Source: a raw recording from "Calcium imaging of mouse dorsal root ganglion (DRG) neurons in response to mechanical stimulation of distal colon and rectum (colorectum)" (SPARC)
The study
The authors stimulate the attached colorectum mechanically and chemically and image whole ganglia, to characterise the sensitivity of colorectal afferents and map where they lie in thoracolumbar and lumbosacral DRGs.

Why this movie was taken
It is one of many recordings collected across ganglia, mice and stimuli, not chosen for what it shows. It films a live ex vivo T12 DRG (female, 16 weeks, zymosan group) by widefield; VGLUT2 neurons express GCaMP6f, brighter when calcium rises. From the file name, the stimulus is probably graded colorectal distension (15 to 60 mmHg); onset times are not recorded. Only a small share of a ganglion's neurons serve the colon. Top panel: fluorescence, reduced in size. Bottom: same field, aligned, each spot's rise over baseline relative to its surroundings (black none, white 4%), lightly smoothed; it hides field-wide changes, and focus shifts, movement or debris can light it up. Rings or crescents there during tissue shifts are probably dust. 175 frames, 0 to 34.8 s, one in 12 kept, so brief events can be missed. Scale not recorded.

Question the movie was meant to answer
Do any neurons in this ganglion change their calcium signal during the stimulus, and if so, where and when?

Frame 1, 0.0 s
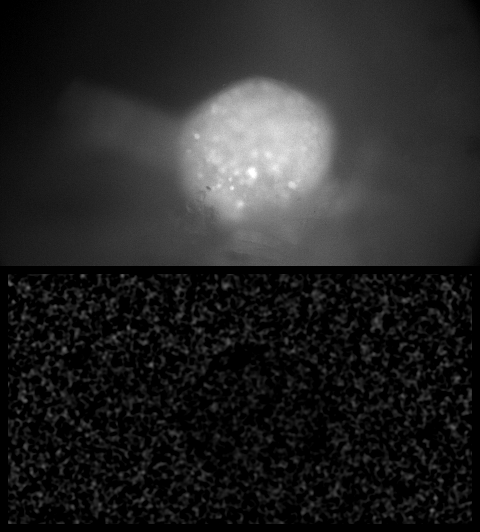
The T12 ganglion holds the cell bodies of sensory neurons, each a pseudounipolar cell with one axon branch running to the periphery and one to the spinal cord; the dim band leaving one side of the rounded ganglion is probably the spinal nerve or dorsal root. In colonic afferents, stretch of the gut wall opens mechanically gated channels at the endings, and if the depolarisation reaches threshold, spikes travel up the axon. When spikes invade the soma, voltage-gated calcium channels open and GCaMP6f brightens within a fraction of a second, then fades over roughly a second or more as calcium is cleared. The probable distension therefore asks which few somata receive colonic input, and zymosan, an inflammatory agent, may have lowered their thresholds.

At this moment no neuron shows a detectable rise over baseline: the change map carries only fine noise, with no soma-sized spot inside the ganglion. A group of somata near one edge of the ganglion already glows above the diffuse haze, but steady brightness is not evidence of firing. Those cells may express more GCaMP6f, lie closer to focus, or hold high resting calcium, perhaps from injury during dissection. Neurons deeper in the ganglion blur together, so weak responses there could be missed.

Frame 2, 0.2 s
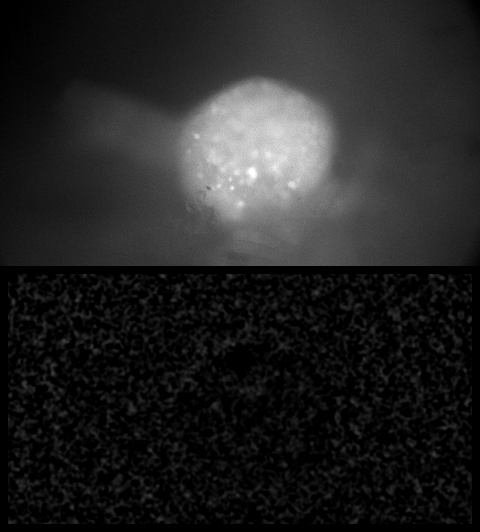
The ganglion stays quiet over these 0.2 s: no neuron raises its calcium detectably above baseline, and the already bright somata near one edge hold the same relative brightness. The change map still shows only fine noise that rearranges from one frame to the next, without a soma-sized spot that persists. A spike burst reaching a soma in this interval would probably still be visible, because GCaMP6f fades more slowly than the gap between these frames; a single spike, or firing in a deep, blurred cell, could stay below the noise.

This silence fits sensory neurons at rest, which in other preparations fire little without input from their endings. It cannot separate a distension that has not started from one too weak to drive colonic afferents with somata in this ganglion, since the onset time is unknown.

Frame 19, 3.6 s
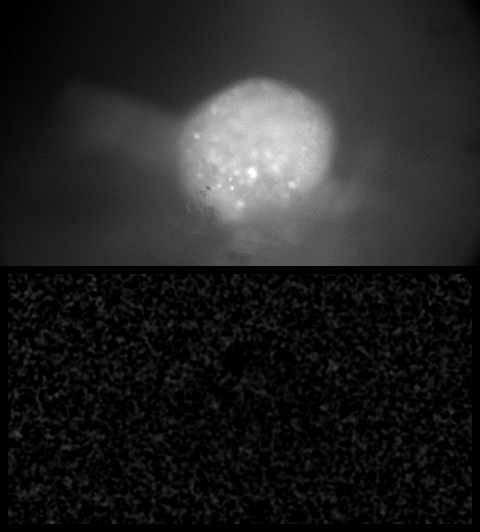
The T12 neurons remain at rest almost to 3.6 s: no soma brightens and stays bright, and the already glowing cells near one edge hold their intensity to within about 0.2%. The ganglion itself is also still, so the faint flicker near its middle is neither a tissue shift nor a lasting calcium rise; it does not rise above the noise. In the last frame one small soma just inside the rim, on the side away from the bright cells, reads about half a percent high. That is too close to the noise to call, but it would be how a slow calcium rise starts.

The longer silence says a little more than before. In other preparations, sustained stretch drives many colonic afferents to fire repeatedly, which would build up somatic calcium over a second or more and should survive the sampling gaps. So no well-focused neuron here is probably firing a sustained train. Either the distension has not begun, or the pressure is still below threshold for any colonic afferents in view. Isolated spikes and deep cells remain untested.

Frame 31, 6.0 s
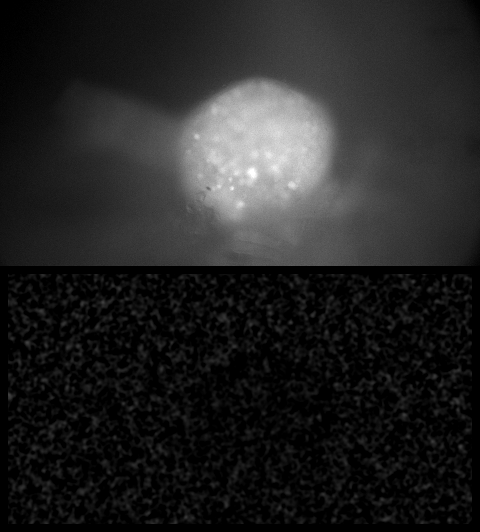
One neuron has now raised its calcium: a small soma just inside the rim, on the side away from the bright cells, brightens by about 1.5% relative to its surroundings between about 3.4 and 4.4 s, then holds that level. It was already visible as a faint round cell, the rise is confined to it, and the tissue does not move while it climbs, so calcium entry explains it better than a shift. A climb over a full second without a sharp onset suggests spikes accumulating in a slightly blurred soma, or a slow calcium leak or release, rather than one burst. The other somata, including the brightest, show no swings.

The whole ganglion, its nerve and the tissue beneath jolt for one frame at 4.6 s. At 5.8 to 6.0 s they shift together by about a twentieth of a soma's width. A pull through the attached nerve or tissue as the colon fills would do this, so distension may be starting now. The rim soma began more than two seconds earlier, so that onset cannot be a response to it. This makes spontaneous activity the likelier reading of the first rise.

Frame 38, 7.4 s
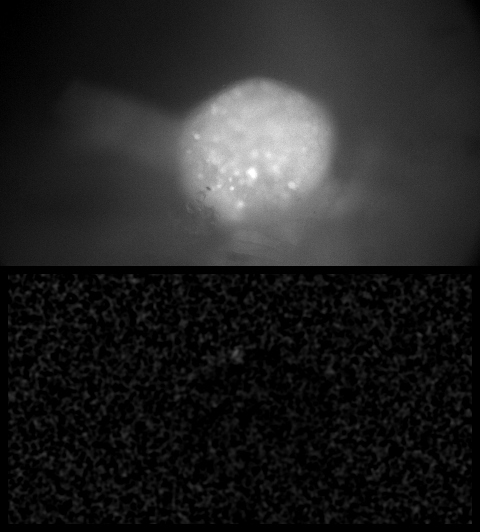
The small soma just inside the rim takes a second step up in calcium, from about 1.5% to nearly 3.5% above its starting level between 5.8 and 7.4 s. The soma-sized spot in the change map near this border at 7.4 s marks this site. The rise stays round and about as wide as neighbouring somata while the tissue around it hardly brightens, which favours calcium in one cell over an edge sliding past. The faint band along the border at 6.8 s is different: it follows the edge of a ganglion that has just shifted, so movement explains it.

The ganglion, nerve and surrounding tissue now hold their small new position, as they would if a filled colon were pulling on them. The second climb starts with that shift, so stretch could have added input to a cell already active. One coincidence does not show this, because the soma was rising before the tissue moved. The well-focused somata elsewhere stay quiet, so if the gut wall is being stretched it has not recruited them.

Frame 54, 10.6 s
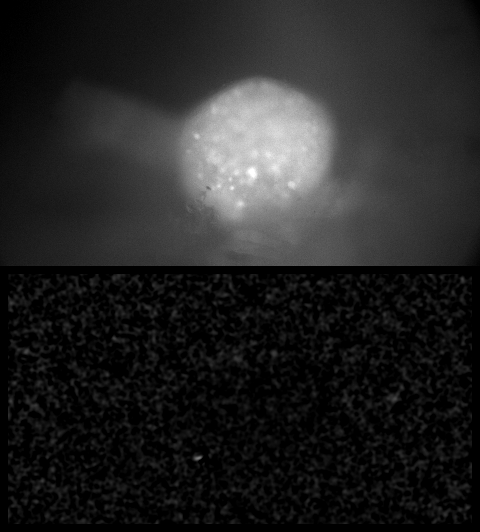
The rim soma keeps its calcium high, at about 3.3% above its starting level from 7.4 to 10.6 s, without a visible decay. A short burst would have faded in that time, so the cell is either firing steadily or clearing calcium very slowly. A second, smaller spot farther along the rim brightens by about 1.6% from 9.4 to 10.2 s and is fading by 10.6 s. It rises compactly in place while the ganglion is steady, as a small neuron firing a brief burst would, though its nature is unproven.

The ganglion slides back towards its first position at about 10.5 s, having held the shift for about 4.6 s. That matches one 5-second pressure step of the published distension protocol (PMC6513768), so this was probably the first step. The rim soma does not dim as the tissue returns, which argues against both a movement artefact and a response that follows pressure. The thin sliver new at 10.6 s pairs a bright and a dark side among the dark specks. A speck nudged sideways explains it; calcium entry does not. The well-focused somata stay steady through the step.

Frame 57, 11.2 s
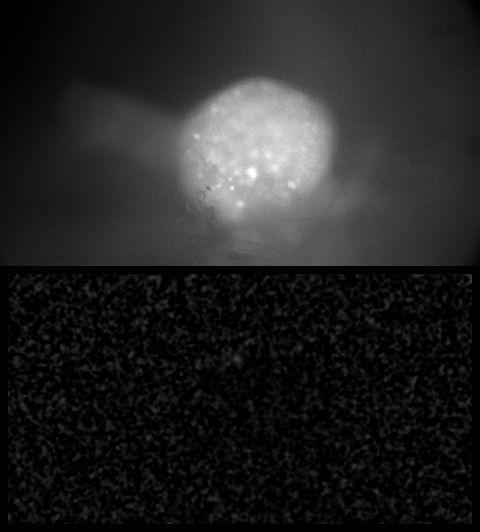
The abrupt loss of the sliver beside the bright somata confirms that no neuron fired there. It had a bright side and a dark side at 10.6 and 10.8 s and was gone by 11.0 s, just as the ganglion settled back after the probable first distension step. A dark speck nudged sideways and then restored explains this; a soma clearing calcium would leave a rounder, longer glow with no dark partner.

At the opposite rim, the active soma holds its calcium about 3.3% above its starting level through the return movement. Because the tissue has moved back and the signal has not, a border shift can no longer explain it. The smaller spot farther along the rim has faded by 11.0 s, a decay of about half a second that fits a brief burst ending. The well-focused bright somata stay steady, so the release of stretch, like its onset, changes nothing visible in them.

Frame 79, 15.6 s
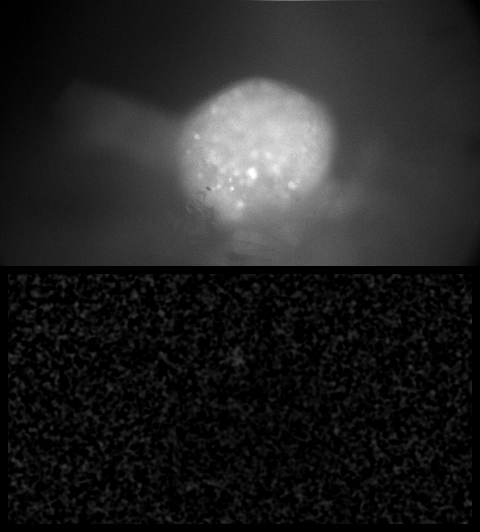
The rim soma stays raised at about 3.5% from 11.2 to 15.6 s, a flat plateau that a single burst cannot explain. It is a steady calcium load in one neuron: continuous firing, continuing release or leak, or very slow clearance would all look like this. The change map shows only about one percent, probably because its baseline already includes much of this long rise. The smaller spot farther along the rim brightens again at 11.4 to 11.8 s and at 12.8 to 13.4 s, by nearly 2% each time, then goes quiet. Repeated rises of about half a second at one fixed place fit a small neuron firing short bursts, although a recurring local focus change is not excluded.

The ganglion shifts again at 12.4 s and holds, slightly farther than before, which is probably the second and stronger pressure step. The faint band along the border at 12.6 s fits that movement. Neither rim cell follows the step: the plateau does not change, and the small cell also flashed in the rest between steps. The well-focused somata stay steady, so no colonic input is evident in them.

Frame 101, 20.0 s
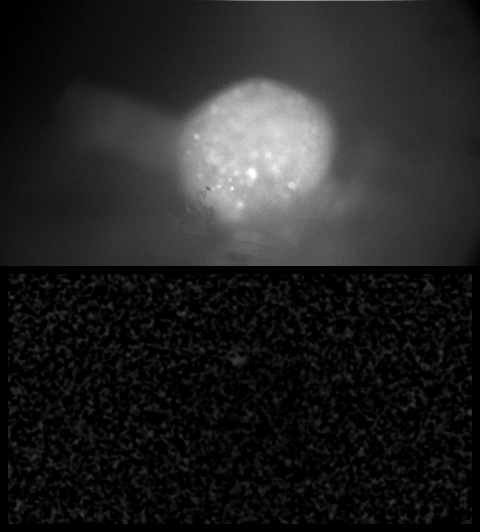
The rim soma holds its calcium about 3.4% above its starting level from 15.6 to 20.0 s, making this a plateau of more than twelve seconds. During it the ganglion slides back at about 17 s, as the probable second pressure step ends, and shifts out again at 18.6 s, as a third begins. The soma rides with the tissue each time and its signal neither drops in the rest nor climbs with the new step. In other work, low-threshold colonic afferents respond at each distension step (PMC6513768), so this cell's calcium is not being set by the pressure from moment to moment. Sustained spontaneous firing or slow calcium handling is likelier.

A brief fleck among the dark specks at 16.8 s comes with the return movement, so debris is the likely source. The faint patch just outside the border at 19.2 s is gone by 20.0 s and lies where there are no neurons. The well-focused somata show no build-up in either step. Their afferents may not reach the colon, or their thresholds may be higher than the pressures so far.

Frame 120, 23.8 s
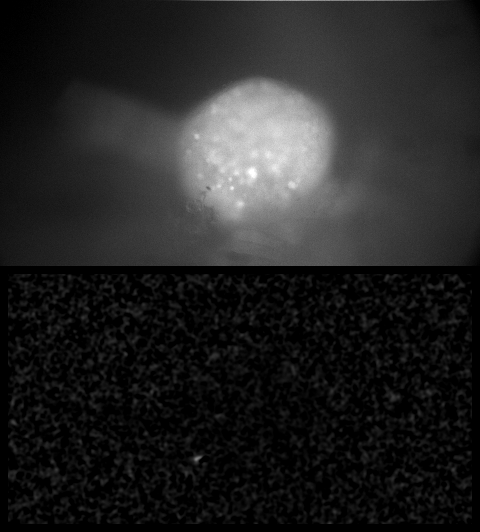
The rim soma begins to lower its calcium between 20.0 and 23.8 s, slipping from about 3.5% to about 2.5% above its starting level. So gradual a fall suggests firing that is slackening, or calcium being cleared against a continuing leak, rather than a train that stopped. It starts while the probable third pressure step is still held, so it could be adaptation, but the earlier plateau ignored the steps.

A second site just inside the same border, farther along, begins to brighten from about 20.6 s and reaches roughly 0.7 to 0.8% by 22.6 s. It is broad and diffuse, as a soma below focus would be. It rises within the third step, but two seconds after that step began and only about three times the noise, so it is a weak candidate.

The ganglion slides back at 23.4 to 23.6 s, when the step ends. The wedge among the dark specks at 23.8 s has a bright and a dark side like the earlier sliver, so a speck displaced by that movement explains it. The well-focused somata stay steady, with no evident colonic input.

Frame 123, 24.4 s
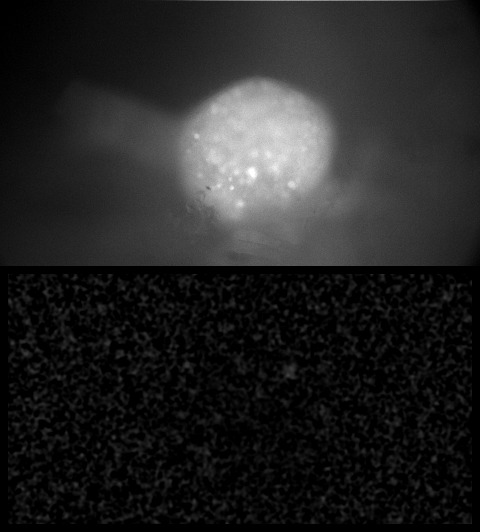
Two sites inside the rim stay raised during the rest after the probable third pressure step. The small rim soma sits about 2.5% above its starting level, still declining slowly. The broader site farther along is about 0.7 to 0.8% up; the compact patch at 24.0 to 24.4 s looks new but continues the faint rise already there at 22.6 s. That patch is ragged and wider than the sharp somata, as expected for a cell below focus.

The broad site did not fall when the ganglion slid back, so it does not track pressure, and its rise was too gradual to mark the start of a burst. Slow activity in a deep neuron and a slow local focus change both remain possible.

The wedge among the dark specks vanished within 0.2 s as the tissue settled, which supports a displaced speck. The well-focused somata stay steady, so the calcium changes in view remain confined to cells near the rim.

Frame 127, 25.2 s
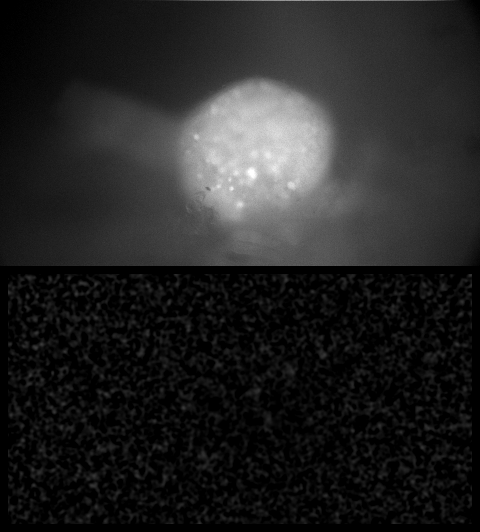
Neither active site loses its signal clearly between 24.4 and 25.2 s. The rim soma stays about 2.5 to 3% above its starting level. The broader site farther along reads about 0.7 to 0.8%, so its dimming in the change map at 24.8 to 25.2 s is flicker near the noise rather than calcium being cleared after a burst. A slow, weak elevation in a blurred neuron, or a slow focus change, fits it better than a short spike burst.

A diffuse signal among the dark specks beside the bright somata appears at 24.6 s and is nearly gone by 25.2 s. It is wider than a soma and has no cell outline, so debris or a local focus change is likelier there. This falls in the rest between pressure steps; the ganglion shifts again at 25.2 s, probably with the fourth and strongest step. The well-focused somata stay steady up to that moment.

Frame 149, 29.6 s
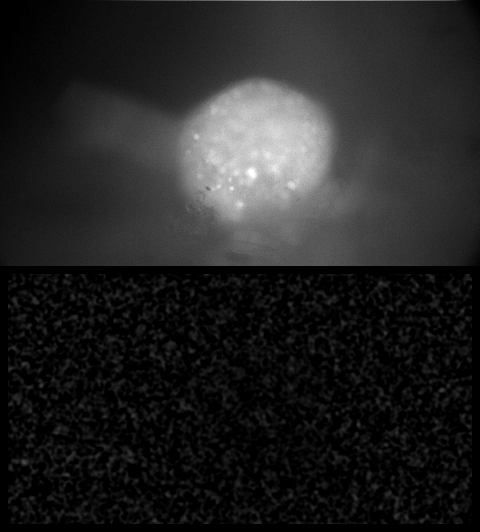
The T12 ganglion now goes through what is probably the strongest distension step, yet no additional neuron responds. From 25.2 s the ganglion holds its largest shift, sideways as well as along the earlier direction, and the well-focused somata stay within a few tenths of a percent of their starting level. In an L6 ganglion of the same mouse filmed under the same kind of protocol, several somata brighten by roughly 7 to 15% during such steps, so a comparable response in focus here would have been obvious.

The rim soma continues its slow decline, from about 2.7% to about 2% above its starting level, and the strongest stretch does not lift it. The broader site farther along falls back to baseline by about 27.8 s and rises again to about 0.6% near 29 s. Its wandering, while the pull stays constant, does not look like a distension response. A deep neuron with slow spontaneous calcium changes could do this, but so could a slightly changing focus.

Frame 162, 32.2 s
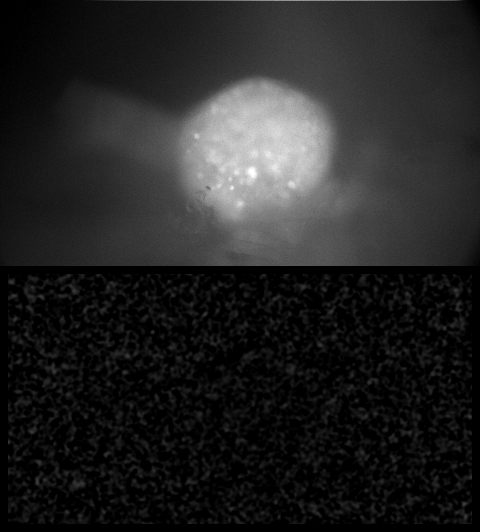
The ganglion slides back at 30.0 s, probably as the last pressure step ends, and its neurons show no change with the release. The well-focused bright somata keep their intensity. The rim soma remains about 2% above its starting level, having lost less than half of its peak rise. Calcium that stays up after stretch ends is not what a distension-driven afferent usually shows, since firing should stop and calcium fall within a second or two. It fits a cell with its own continuing activity or poor calcium control, perhaps from injury in dissection.

The broader site farther along the rim stays within about twice the noise and gives no clean rise and decay, so it adds no case for bursting. Through the whole probable stimulus, then, no resolved soma has followed the pressure. Few colonic afferents may lie in focus here, or the ones in view may serve other tissues.

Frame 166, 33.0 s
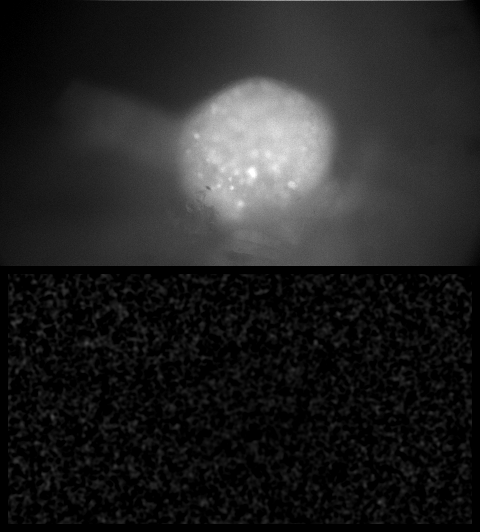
The T12 neurons stay as they were from 32.2 to 33.0 s. The rim soma holds about 2 to 2.7% above its starting level, no other soma builds up calcium, and the well-focused bright somata keep their intensity. The faint trace at the broader site farther along the rim is within about twice the noise and shows no rise and decay.

The ganglion has been still since it slid back at 30.0 s, so this probably lies after the last distension step. Continued calcium in the rim soma with no stretch acting supports activity of its own over colonic drive. The slightly brighter mottling at 33.0 s lies outside the ganglion, near the far end of the dim nerve or root. It appears in a single frame where the tissue is dim and noise is proportionally larger, so it is not evidence of axonal calcium entry.

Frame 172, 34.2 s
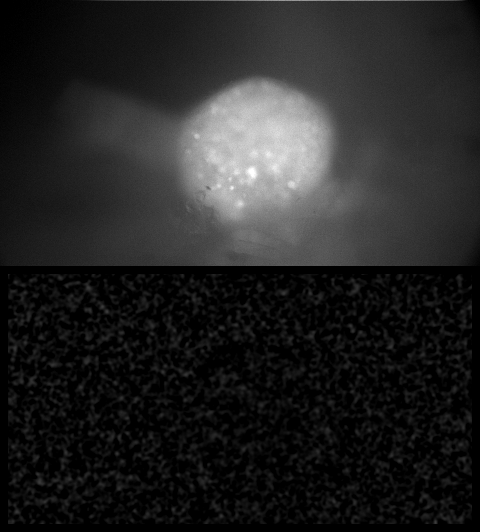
The T12 neurons show no new calcium change from 33.0 to 34.2 s. The rim soma is still about 2 to 2.7% above its starting level, with no sign of the rapid clearance expected once a spike train stops. The well-focused bright somata hold their intensity. The ganglion is still, so the faint haze inside the border from 33.8 s is not a tissue shift; it is no stronger than the surrounding flicker and has no soma outline. The mottling near the nerve or root at 33.0 s did not persist, which supports noise rather than axonal calcium entry.

Across almost the whole recording, then, one neuron has raised its calcium clearly and lastingly: the small rim soma, climbing from about 3.4 s to 7.4 s, holding to about 20 s and then falling slowly. No soma has risen and fallen with the probable pressure steps. This does not show that T12 lacks colonic afferents: they may be few, deep or below threshold.

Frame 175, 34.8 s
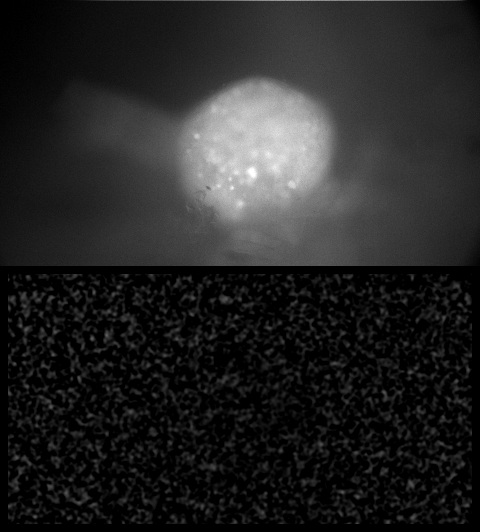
One T12 neuron ends the recording with its calcium still above where it began: the small rim soma stays roughly 2% up between 34.2 and 34.8 s, while the well-focused bright somata hold their intensity. At 34.8 s the mottling strengthens at once across the whole field, including the background where there are no neurons, so it is noise and not a synchronous calcium rise. The one compact spot in that frame lies outside the ganglion.

The answer from this movie is therefore one clear, slow calcium rise and no confirmed distension response. The rim soma started before the tissue first shifted and ignored each later step, so its activity is probably its own, although stretch may have contributed to its second climb at 5.8 s. The smaller rim cell that flashed between 9.4 and 13.4 s, and the faint broad site after 20.6 s, did not follow the steps either. Colonic afferents may be absent from the focal plane, below threshold or firing too sparsely to load their somata. One ganglion cannot show whether zymosan changed their sensitivity.

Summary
The T12 ganglion holds sensory somata whose axons link peripheral tissue to the spinal cord. In colonic afferents, wall stretch gates channels at the endings. Spikes that invade the soma open voltage-gated calcium channels, and GCaMP6f reports that entry by brightening, then fading as calcium is cleared.

Here one small soma just inside the rim, opposite the bright cells, clearly raised its calcium. It climbed about 1.5% from 3.4 to 4.4 s and again from 5.8 to 7.4 s, held near 3.5% until about 20 s, and was still about 2% up at the end. A smaller spot farther along the rim flashed by 1.5 to 2% at 9.4 to 10.8, 11.4 to 11.8 and 12.8 to 13.4 s. A broad, faint site rose by under 1% after 20.6 s. The bright somata stayed steady.

The whole ganglion shifted by about a twentieth of a soma's width in four holds (about 5.8 to 10.5, 12.4 to 17, 18.6 to 23.5 and 25.2 to 30 s). These probably mark the four pressure steps; the published protocol uses 5-second steps (PMC6513768). Slivers among the dark specks at 10.6 and 23.8 s came as the tissue slid back and pair a bright with a dark side, so displaced debris explains them.

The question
One neuron changed its calcium signal clearly, but none gave a confirmed response to distension. The rim soma's rise began more than two seconds before the first shift and did not fall in the rests; it moved with the tissue and stayed round, so movement does not explain it. Stretch may have added to its second climb. Among 58 resolved somata, none differed between steps and rests by more than about 0.25%, whereas several L6 somata of the same mouse rose 7 to 15% at these same times in their own recording. Step times are inferred: another T12 distension recording shifts at the same times, and a shear-flow recording shows one long hold instead. Deep cells, single spikes, brief events and rises in the brightest soma, which is partly saturated, could be missed. Other work places colorectal afferents in T10 to L1 ganglia, but more densely in lumbosacral ones (PMC12401814).

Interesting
1. The rim soma holds calcium for about 30 s without following pressure, and the same place is flat in two other recordings of this ganglion. It may fire tonically, leak calcium after injury, or clear it slowly. That the rise is cellular is fairly certain; its cause is not. Test: intracellular recording, lidocaine on the nerve, and repeated trials.

2. The smaller rim spot also flashes briefly in the other two T12 recordings, under distension and shear. A spontaneously bursting neuron is plausible, a local optical change less so. Confidence is moderate. Test: full frame rate with a calcium-insensitive marker, and sodium channel block.

3. L6 responds strongly while T12 does not, under similar stimulation in one mouse. Sparser innervation, higher thresholds or depth could explain it, and zymosan's effect cannot be judged from one ganglion. Test: retrogradely label colonic neurons, compare saline controls, and finish with high potassium.

